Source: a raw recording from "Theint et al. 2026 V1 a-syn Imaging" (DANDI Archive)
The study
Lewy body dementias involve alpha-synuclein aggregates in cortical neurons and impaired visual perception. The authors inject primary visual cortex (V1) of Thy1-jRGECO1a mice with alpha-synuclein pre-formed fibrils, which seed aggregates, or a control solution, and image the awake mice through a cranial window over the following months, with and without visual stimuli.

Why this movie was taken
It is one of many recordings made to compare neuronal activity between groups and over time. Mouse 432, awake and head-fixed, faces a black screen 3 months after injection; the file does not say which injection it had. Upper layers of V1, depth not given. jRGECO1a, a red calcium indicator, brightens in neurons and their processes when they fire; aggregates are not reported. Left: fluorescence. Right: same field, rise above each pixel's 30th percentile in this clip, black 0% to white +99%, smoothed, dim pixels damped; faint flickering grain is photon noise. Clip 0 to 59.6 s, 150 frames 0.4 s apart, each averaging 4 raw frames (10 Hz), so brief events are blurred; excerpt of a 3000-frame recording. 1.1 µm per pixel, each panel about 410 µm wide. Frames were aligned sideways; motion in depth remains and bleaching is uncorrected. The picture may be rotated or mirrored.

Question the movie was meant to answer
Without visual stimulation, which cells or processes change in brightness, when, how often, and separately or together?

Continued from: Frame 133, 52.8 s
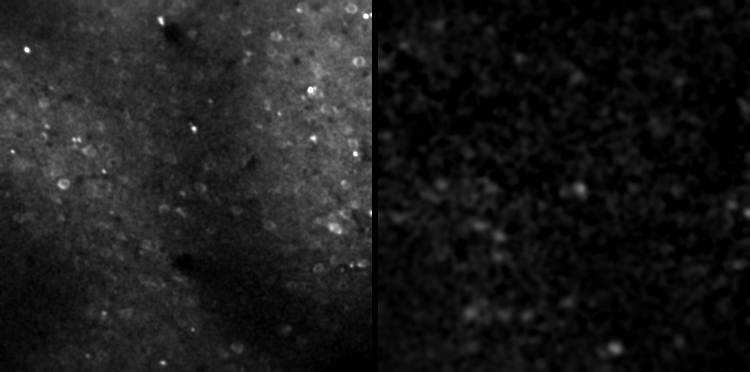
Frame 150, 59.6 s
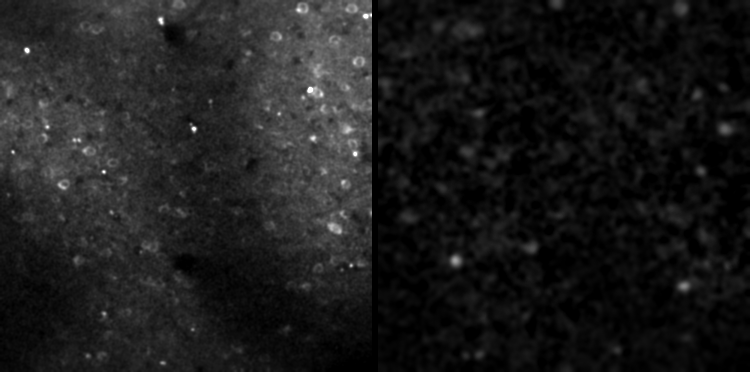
The network passes through a sustained surge of shared drive, dips, surges again, falls to a deep quiet, and ends as activity restarts. At 54.0 s a loose group of somata near the lower vessel gap is raised. At 54.4 s the neuropil jumps across the field and one of that group fires off the scale, staying very bright at 54.8 s. The neuropil then stays high to 56.0 s while different somata brighten in turn. The ringed soma below the paired compact spots, a frequent firer, is brilliant at 54.4 and 55.2 s, weaker between, and near baseline at 56.0 s. Its ring stays visible, so separate spike bursts are likely. The paired spots merge and the row of compact points fades around 55.2 to 56.0 s, so depth movement probably inflates the later part of the rise but not its start.

The neuropil is at baseline by 56.8 s, when that same soma fires once more, and rises again at 57.2 s with other somata, including one beside the vessel gap. One at the field edge flares at 57.6 s. Nearly everything is at baseline by 58.4 s. At 59.6 s the fainter partner of the ringed soma fires without it, as weak neuropil signal begins to return.

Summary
Excitatory neurons in the upper layers of V1 stay active without patterned visual input, probably driven by recurrent cortical input and the animal's internal state. Spikes admit calcium, jRGECO1a brightens, and calcium is then cleared, so most somatic episodes last about 0.4 to 1.2 s. The network alternated between two modes. In one, neuropil and several somata rose together, most strongly at 0.8, 6.8, 32.4, 34.8, 36.8, 38.8, 43.2, 54.4 to 56.0 and 57.2 s, more weakly at times such as 9.2, 20.4 and 27.6 s. This probably reflects shared drive. In the other, a few neurons fired strongly over quiet neuropil, as from 13.6 to 14.8, at 22.8 to 24.4 and from 39.6 to 41.2 s. Quiet lulls came at about 15.6 to 17.2, 30.4 (the deepest), 46.4 and 58.4 s. Some neurons fired repeatedly: one ringed soma had more than ten episodes, and the soma beside the paired compact spots peaked at 36.8, 38.0 and 42.0 to 42.8 s. From 32.4 to 38.8 s, and again at about 44.8 and 55.2 to 56.0 s, anatomy changed along with brightness, so depth movement probably inflated several broad rises. The movie ends with a few neurons firing as weak neuropil signal returns.

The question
The movie answers this partly. Ringed somata change most clearly, with neuropil and a few possible dendrites (7.2, 43.6 s); most compact spots do not track firing. Cells fire mostly separately or in partial overlap, with broad joint rises every few seconds to over ten seconds. Individual cells range from one clear episode to more than ten in a minute. How often events are truly shared remains uncertain, because focus shifts (for example 34.8 s) mimic or hide them. Spikes cannot be counted at 0.4 s sampling. One mouse with unstated injection cannot show any effect of alpha-synuclein.

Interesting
1. Two neurons about 84 µm apart fired together again and again (13.6 to 14.8, 20.4, 22.8, 26.8, 30.8, 40.4 and 54.4 s). Their correlation stays high (0.73) after removing neuropil and anatomy-related change, in both halves of the clip, and exceeds that of time-shifted traces. Yet the brighter fired alone at 24.4 s and the fainter at 59.6 s, so they probably share input without being locked together. Confidence is moderate, from one minute. Test: correlate them over all 3000 frames.

2. Compact bright spots persist while adjacent somata fire, and one splits into several points with focus. They are probably indicator in lysosomes, where jRGECO1a is known to accumulate (PMC6181368, PMC4846379), though lipofuscin is possible. I am fairly sure they do not report ordinary firing; a small body at the end of one row is an exception and flares at 38.8 and 50.4 s. Test: emission spectra, indicator-negative mice, and later staining for lysosomes and phosphorylated alpha-synuclein.

3. Broad neuropil rises sometimes coincide with tissue displacement, but displacement is not required: overall brightness varied about as much in the first 32 s, when anatomy was stable, as later (about 5%), and as much in another, steadier recording of this mouse. Coherent neuropil over at least 200 µm is known in V1 (PMC5519560). Arousal or movement could cause both; the cause is open. Test: record running and pupil size, with a calcium-insensitive second label and fast volumetric imaging.

